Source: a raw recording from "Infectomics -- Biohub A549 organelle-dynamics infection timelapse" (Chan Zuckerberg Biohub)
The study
Live A549 human lung adenocarcinoma cells carrying a fluorescent organelle reporter are imaged in 3D over time on Mantis, a combined label-free and light-sheet microscope, without virus or with Zika or Dengue virus. The collection pairs organelle fluorescence with label-free images. With this mitochondrial marker, uninfected and Dengue (MOI 5) wells are listed.

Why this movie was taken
It is one of 12 uninfected control fields (wells B1 and B4), this one from well B1; no virus or vehicle was added. Top panel: TOMM20 (mitochondria, green), the archive's projection, which may not span the cells' whole depth; gamma 0.7, fixed contrast, brightest parts can saturate. A viral sensor (magenta) is listed, but this well shows only background there, so its cells appear to lack it. Bottom panel: label-free phase of the same field, one plane. 0.189 µm per pixel; 50 frames, 28 min apart, from 4.5 h to 27.37 h after the plate's other wells were infected (taking the archive's 'hours post perturbation' as the first frame). No clock is printed. Bleaching, drift and focus are uncorrected. Fields of one well may overlap. The recording was not chosen for what it shows.

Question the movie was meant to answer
How do the mitochondrial signal and the cells look over about 23 h without virus, for comparison with infected wells?

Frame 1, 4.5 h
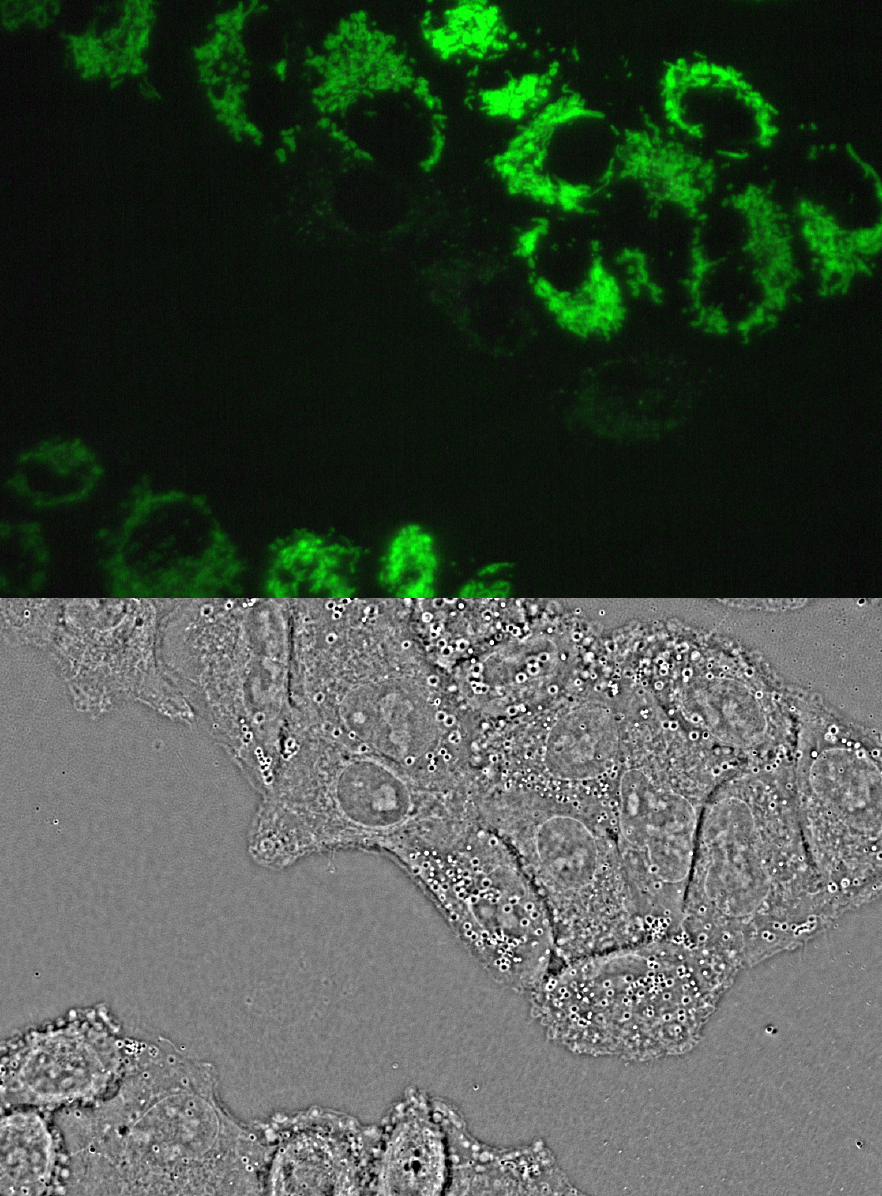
These A549 cells, a lung adenocarcinoma line with features of alveolar type II cells, grow as adherent epithelial islands and are here left without virus. TOMM20 is a receptor of the outer-membrane complex that imports proteins into mitochondria, so the reporter shows where mitochondria lie and how they are shaped, but not their membrane potential or respiration. Mitochondria normally travel along microtubules and keep fusing and dividing. This field sets the baseline for how that network, and cell growth and movement, change over about 23 h, against which Dengue-infected wells can be judged.

At 4.5 h the cells appear healthy and in interphase: they are spread and closely joined, with smooth nuclear outlines and distinct nucleoli in phase, and two islands face each other across bare substrate. Mitochondria crowd around the nuclei as rings or one-sided caps of short rods and tangled threads, leaving the outer cytoplasm sparse. Three cells along the upper island's free edge have almost no TOMM20 signal yet are intact in phase, so they probably express little reporter rather than lack mitochondria; brightness therefore cannot be compared between cells as mitochondrial mass. Many cells also hold round refractile granules, probably lipid droplets or lamellar-body-like vesicles, in amounts that vary widely between neighbours even without infection.

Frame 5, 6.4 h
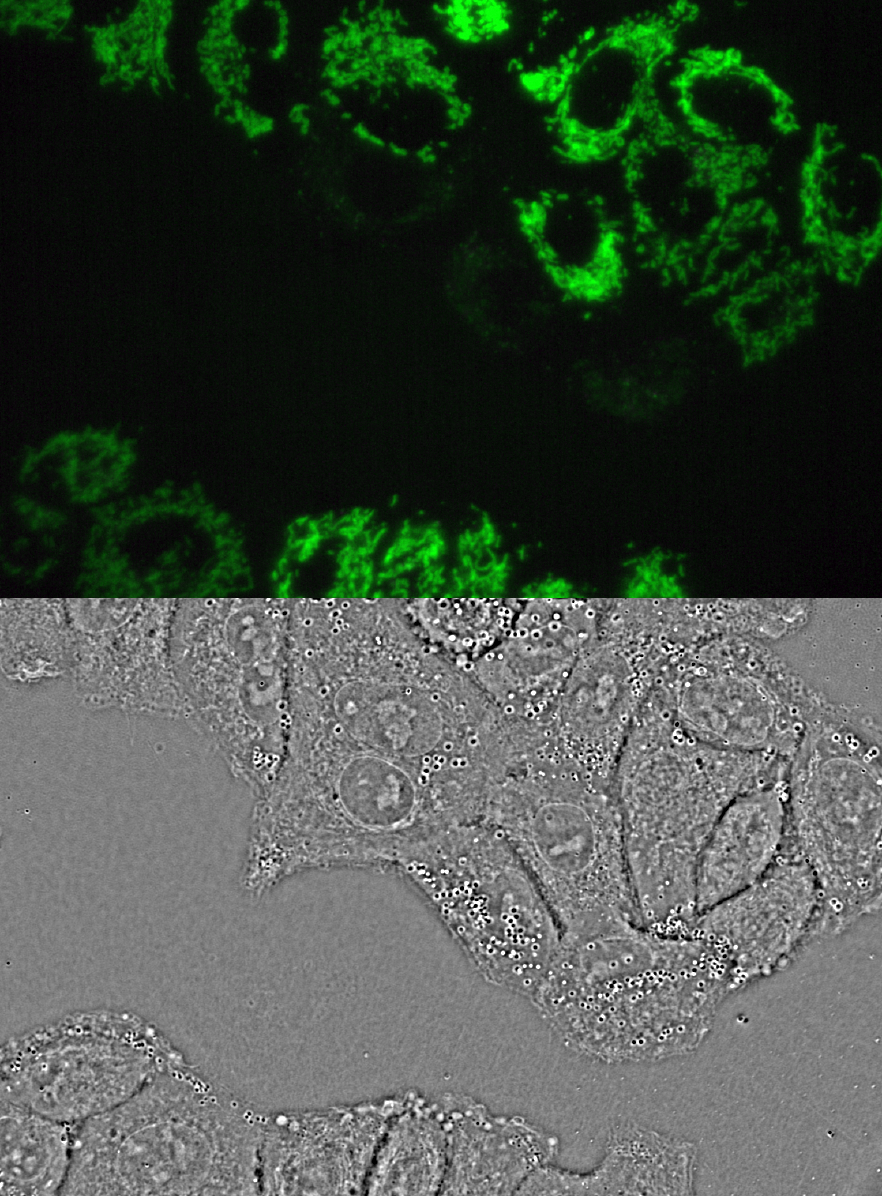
The control cells are proliferating: one cell near the right edge of the upper island has gone through mitosis and now lies as two daughters separated by a fresh boundary. It was still spread at 5.4 h, rounded up by 5.9 h and split by 6.4 h, so rounding and cleavage together took under an hour. When it was round, its TOMM20-labelled mitochondria were short pieces scattered around a clear centre, probably the space held by the spindle and chromosomes. In other cells, CDK1 activates the fission protein Drp1 at mitotic entry, which helps share mitochondria out. Both daughters inherited a good supply, already including longer threads, consistent with fusion resuming as they respread. The weaker signal while round probably reflects dispersal and extra height outside the projection, not loss.

The neighbour on the inner side broadened as the dividing cell withdrew. The lower island has also pushed a thin lamella into view at the gap, while its mitochondria stay farther back.

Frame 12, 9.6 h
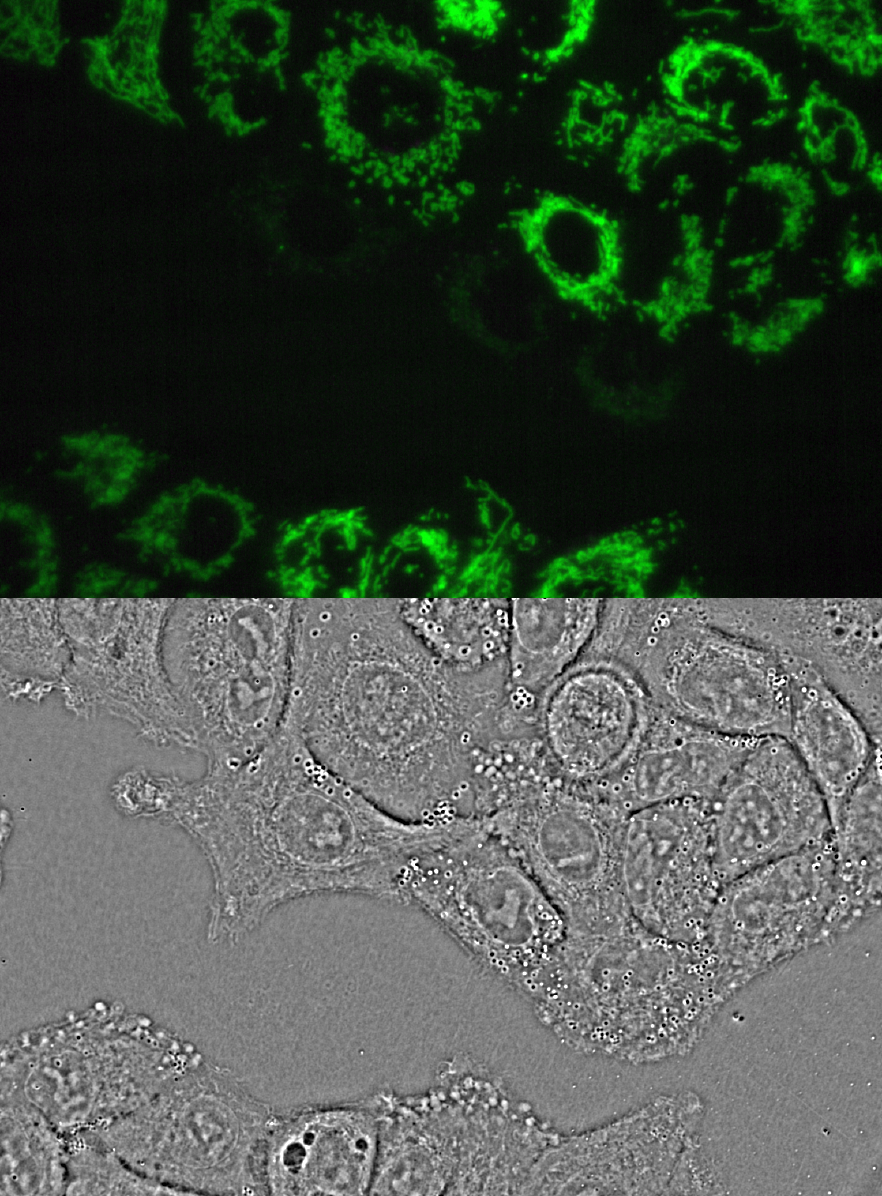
Divisions continue in this unperturbed sheet, and mitochondria are repackaged each time. The broadened neighbour noted earlier was itself about to divide: it is round at 6.8 h with dim, scattered TOMM20 fragments, and two daughters lie there by 7.3 h. Their mitochondria have since regathered into dense one-sided clusters. A cell at the upper island's outer edge draws in its margin at 7.3 h, is a sphere on retraction fibres at 7.8 h and lies as two thick daughters by 8.2 h; the one inside the field regains long mitochondrial threads by 8.7 h. A lower-island cell rounds at 7.3 h, held by fine retraction fibres, and the area is respread by 8.2 h, so it probably divided too. A strongly labelled upper-island cell rounds between 9.2 and 9.6 h, its bright ring breaking up into short, dispersed pieces, as in the earlier mitoses.

A weakly labelled edge cell migrates into the gap, extending ruffled protrusions while its nucleus follows by about 10 µm. The cell behind it spreads, its mitochondrial cap becoming a full ring.

One lower-island cell has gained large vacuoles by 8.2 h, possibly macropinosomes or swollen endosomes, yet keeps threadlike mitochondria. Vacuolation alone is therefore not a sign of infection here.

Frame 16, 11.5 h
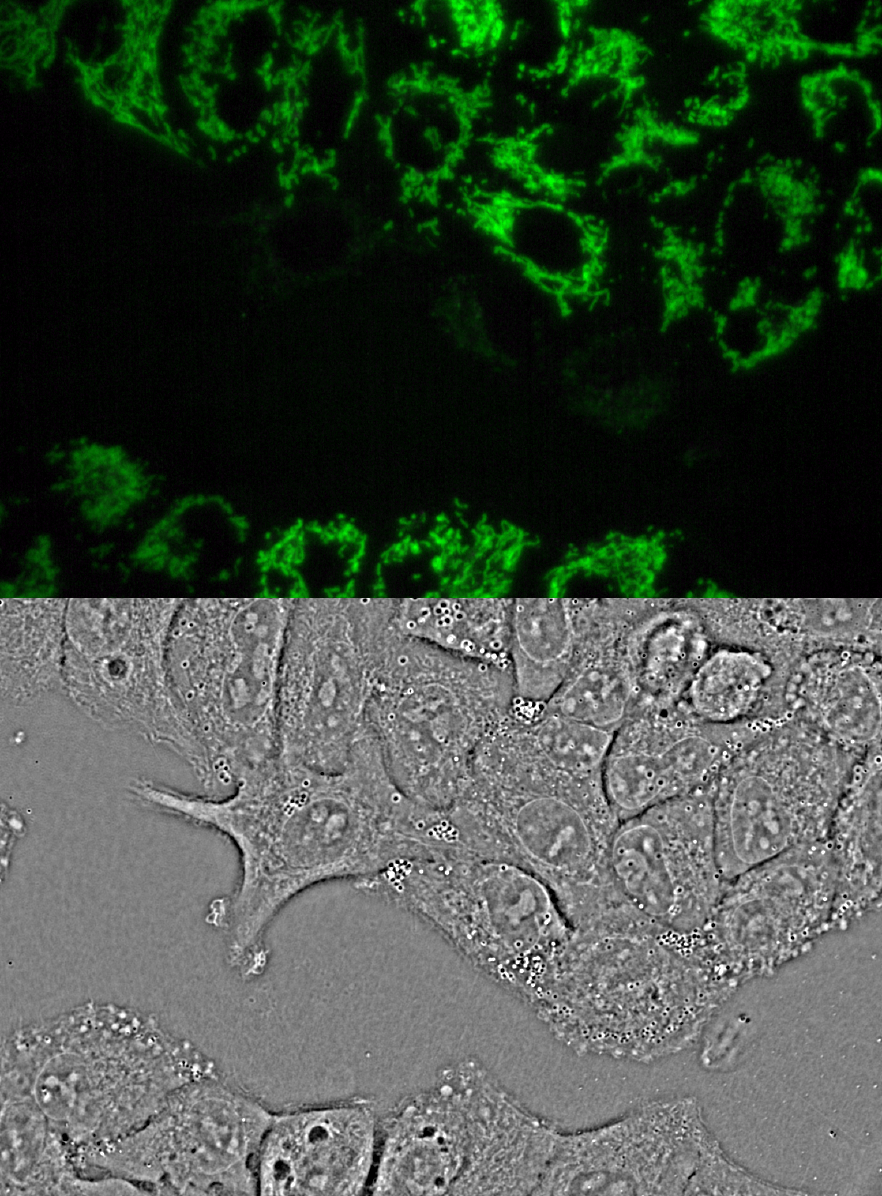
The sheet keeps dividing: three upper-island cells have passed through mitosis. The bright cell that was round at 9.6 h has split by 10.1 h, confirming that division; mitochondria in one daughter are already threadlike. The broad cell behind the migrating edge cell rounds by 10.1 h on radiating retraction fibres, cleaves by 10.6 h and respreads as two by 11.5 h. Before rounding it held short, separate rods and indistinct nucleoli, so its earlier full ring may have been a late-G2 or prophase state; its daughters' longer tubules fit renewed fusion. A third cell is round at 10.6 and 11.0 h and has become two still-rounded daughters by 11.5 h, their mitochondria fragmented.

The edge cell makes little headway: its nucleus stays put while its broad ruffles narrow into thin arms with concave edges between them, probably actomyosin tension outweighing protrusion. Vacuoles persist in the lower-island cell and now appear in its neighbour, showing they arise repeatedly without virus.

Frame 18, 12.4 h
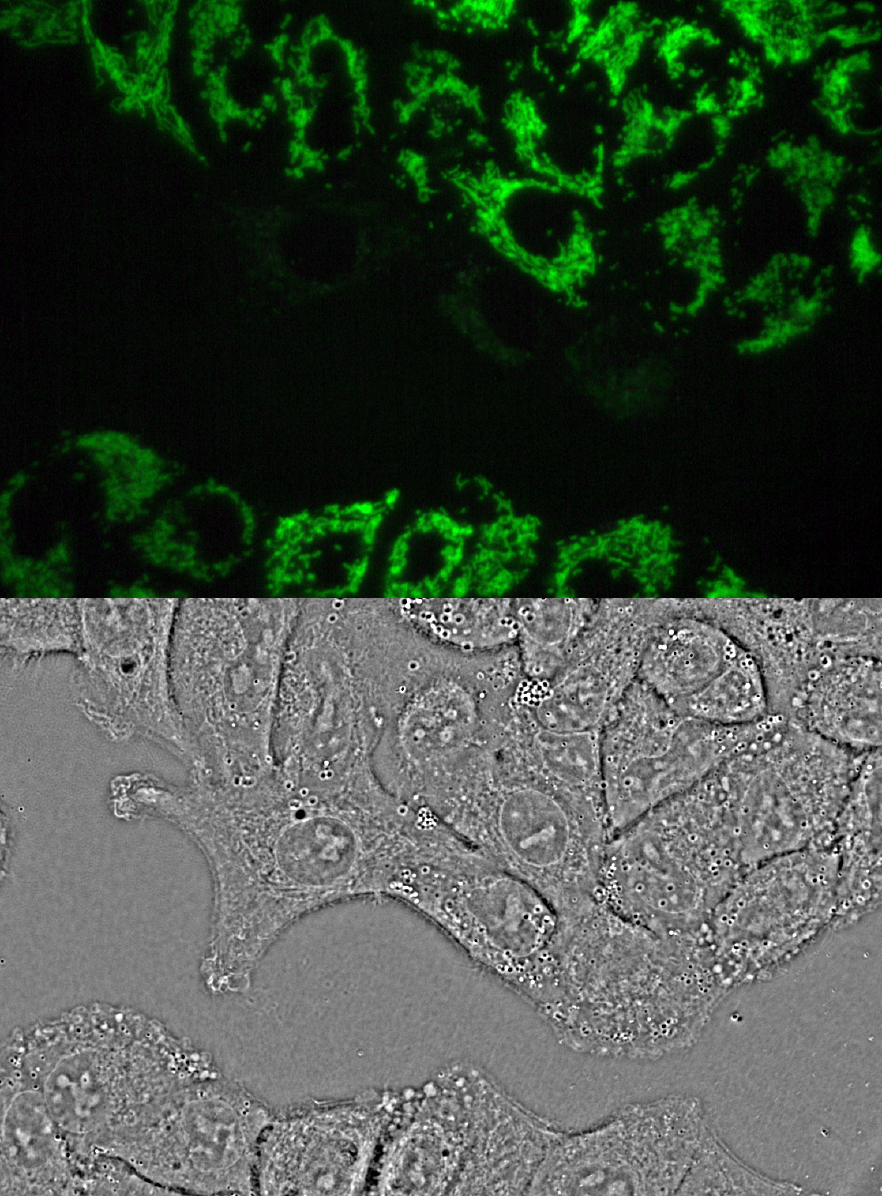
The last dividing pair is returning to interphase: both daughters are still thick at 12.0 h, but by 12.4 h they have flattened against each other and at least one shows a nuclear outline. Their TOMM20 fragments have gathered into clusters around the nuclei, as after the earlier mitoses. No new cleavage is clear in this interval, but a cell cut off by the upper border is rounded on radiating retraction fibres at 12.0 h and has relaxed by 12.4 h, so another division may have happened mostly out of view. The brightest cell remains in interphase, because the bar in its nucleus lies inside an intact envelope and is therefore probably a nucleolus rather than a metaphase plate. Its threadlike mitochondria shift from a closed ring to a cap mainly on the side facing the gap.

The edge cell is spreading again: membrane fills in between its arms, a ruffle covers the upper tip, and its nucleus shifts slightly toward the gap. Protrusion now seems to be outpacing contraction.

The large vacuoles in the two lower-island cells are no longer evident, while their mitochondrial networks persist. The vacuoles probably shrank or emptied, though some may lie outside the single phase plane.

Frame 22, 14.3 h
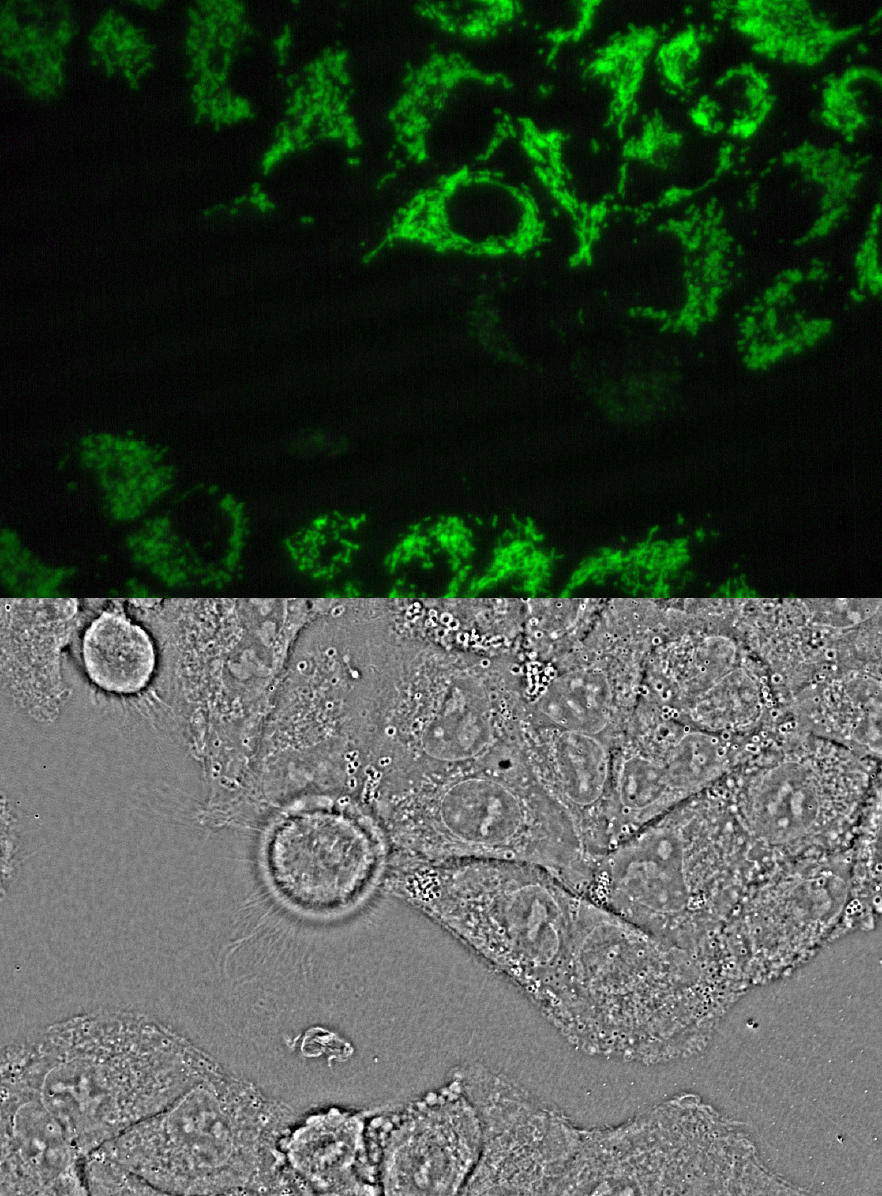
The sheet's leading cell has abandoned migration and rounded up, probably to divide. Through 13.8 h it was still filling in the membrane between its arms and ruffling, but by 14.3 h it is a sphere on its old footprint, tethered by radiating retraction fibres. Mitotic entry dismantles focal adhesions, through CDK1-driven kindlin loss in other cells [PMC9106588], and raises cortical tension, which would explain so abrupt a switch.

Two other cells are further along. A cell on the same island edge has drawn in and lost its nucleoli by 13.8 h; by 14.3 h it is a sphere only about 14 µm across, against about 22 µm for the leading cell, its long mitochondrial threads replaced by a compact, mottled cluster. It abuts another body at the field border, so it is probably already a daughter. In the lower island, the formerly vacuolated cell is contracted and without nucleoli at 13.8 h. By 14.3 h it is much smaller and blebbing, with a chromatin-like bar at its centre and its TOMM20 network broken into short, separate rods. This fits late mitosis with polar blebs, the sister lying largely below the field.

The brightest cell stays in interphase: its intranuclear bar has become lobed within an intact envelope, supporting the nucleolus reading. Its nucleus has crept about 10 µm toward the leading cell, and its threads again encircle it.

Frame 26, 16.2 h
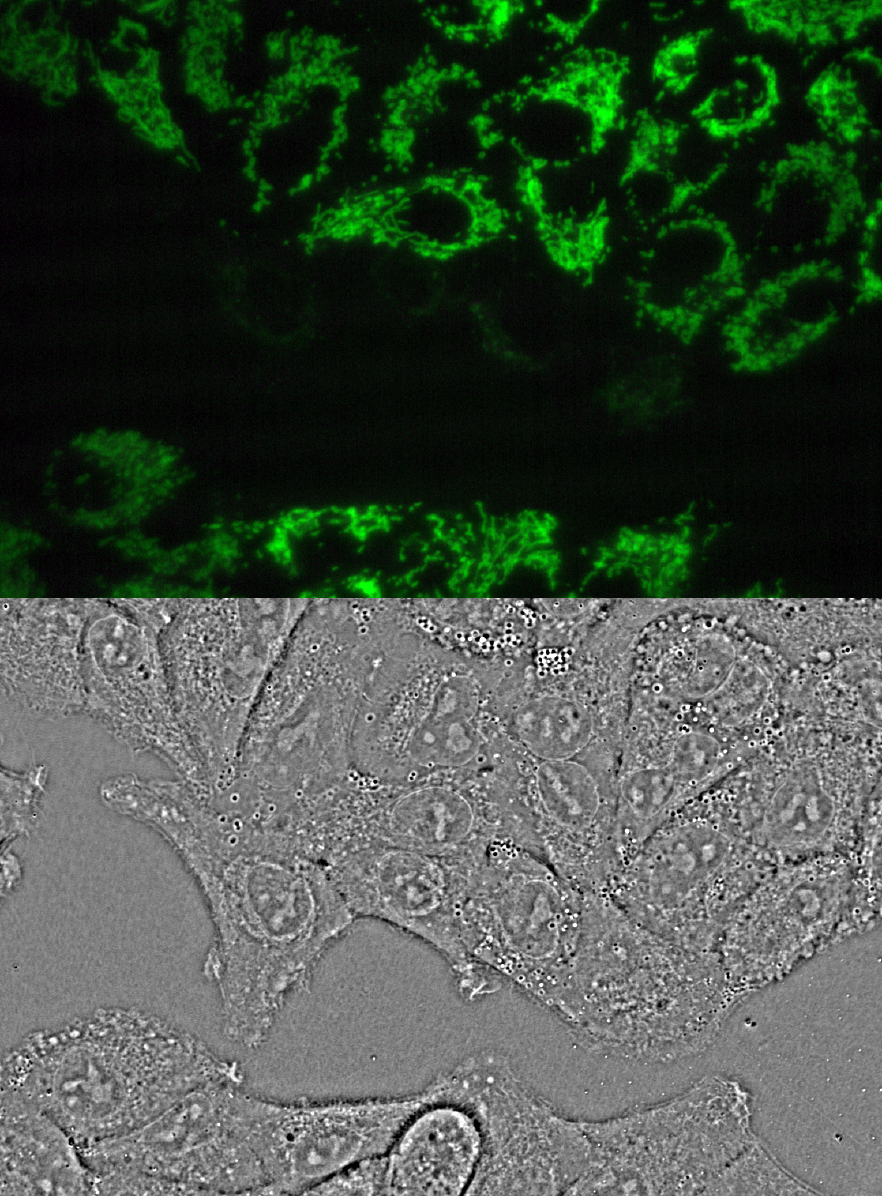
The leading cell's rounding is now confirmed as mitosis: by 14.8 h two daughters lie in its place, and by 16.2 h both are flat with clear nuclear outlines. The outer daughter quickly resumes the lead, sending arms along the island edge and across the gap, probably guided by the adhesive footprint and retraction fibres its mother left. Both show only faint perinuclear TOMM20 rings, so weak labelling passed to them with the mother's cytoplasm, as expected of heritably low reporter expression.

The other two rounding cells have probably divided as well, each with a sister cut off by the field border. The one on the upper edge respreads by 14.8 h with threadlike mitochondria, its new nucleus narrower than before, and a thick boundary separates it from a cell above. The blebbing lower-island cell elongates along the free edge by 14.8 h, separated by a new thick boundary from a cell beneath; a small nucleus with nucleoli is back by 15.2–15.7 h. Its neighbour has since thickened into a smooth dome with no nuclear outline at 16.2 h and broken-up mitochondria, probably in mitosis.

The brightest cell stretches its mitochondria towards both ends by 15.7 h, then partly restores the ring, consistent with remodelling as the daughters spread beside it.

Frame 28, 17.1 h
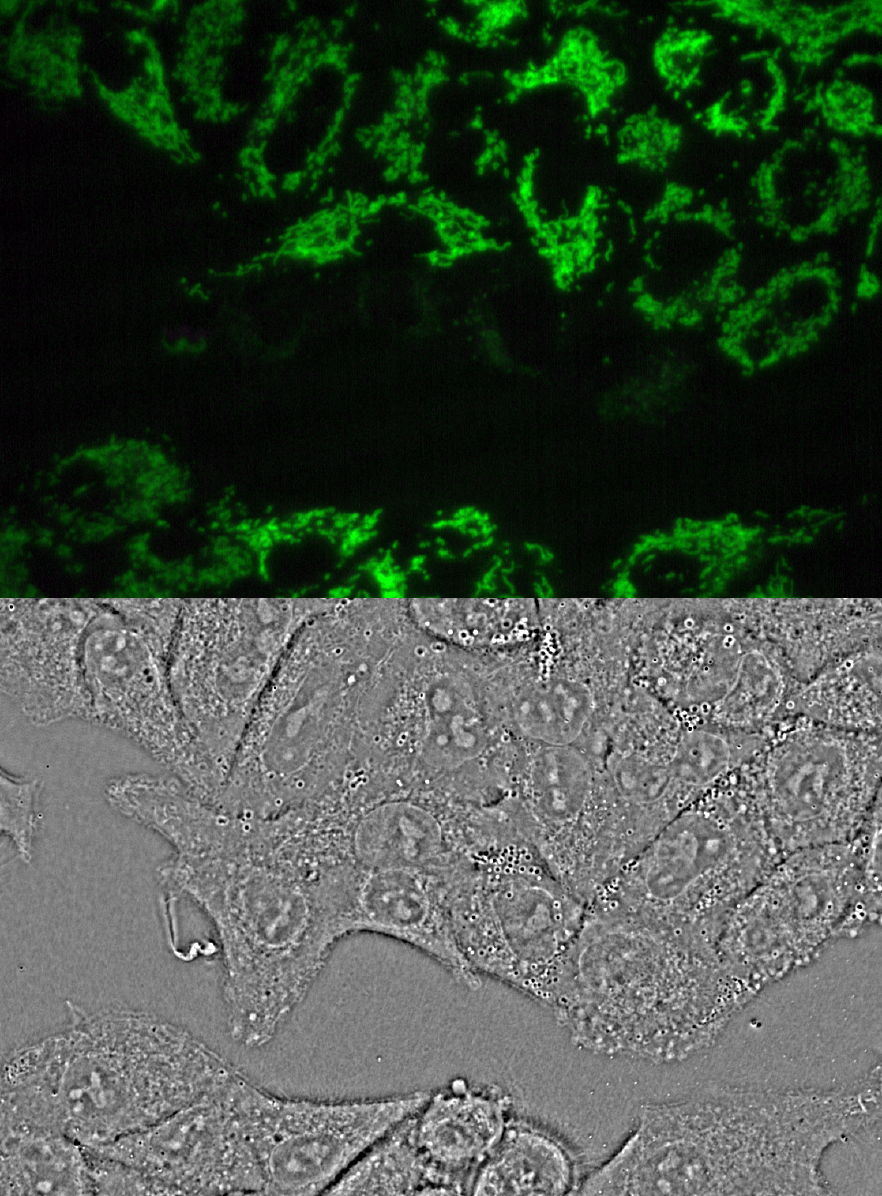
Lower-island cells are going through mitosis one after another. The domed cell, rounded and without a nuclear outline at 16.2 h, is about half as large and blebbing at 16.6 h, its mitochondria in short pieces, and by 17.1 h it again shows a nucleus with an arch of mitochondria beside it. This fits cleavage with polar blebs, the sister lying mostly outside the field. The neighbour on its far side, still spread with long mitochondrial threads at 16.6 h, rounds by 17.1 h on short retraction fibres, drawing in its lamella and exposing substrate while its threads give way to sparse short pieces around a clear centre. Because it was still spread when the dome had already shrunk, it is a second cell entering mitosis rather than the dome's sister. The elongated cell that blebbed earlier stays flat along the free edge with its nucleus, and the cell beyond keeps its threads and spreads.

The brightest cell's nucleus moves about 7 µm toward the leading daughter, opening its mitochondrial ring into two masses joined by an arch, with a strand trailing toward the gap. Mitochondria are probably being displaced by the nucleus and carried along microtubules.

The leading daughter's gap-facing arm barely advances. The faint signal beside it matches a refractile fragment, probably autofluorescent debris rather than viral sensor.

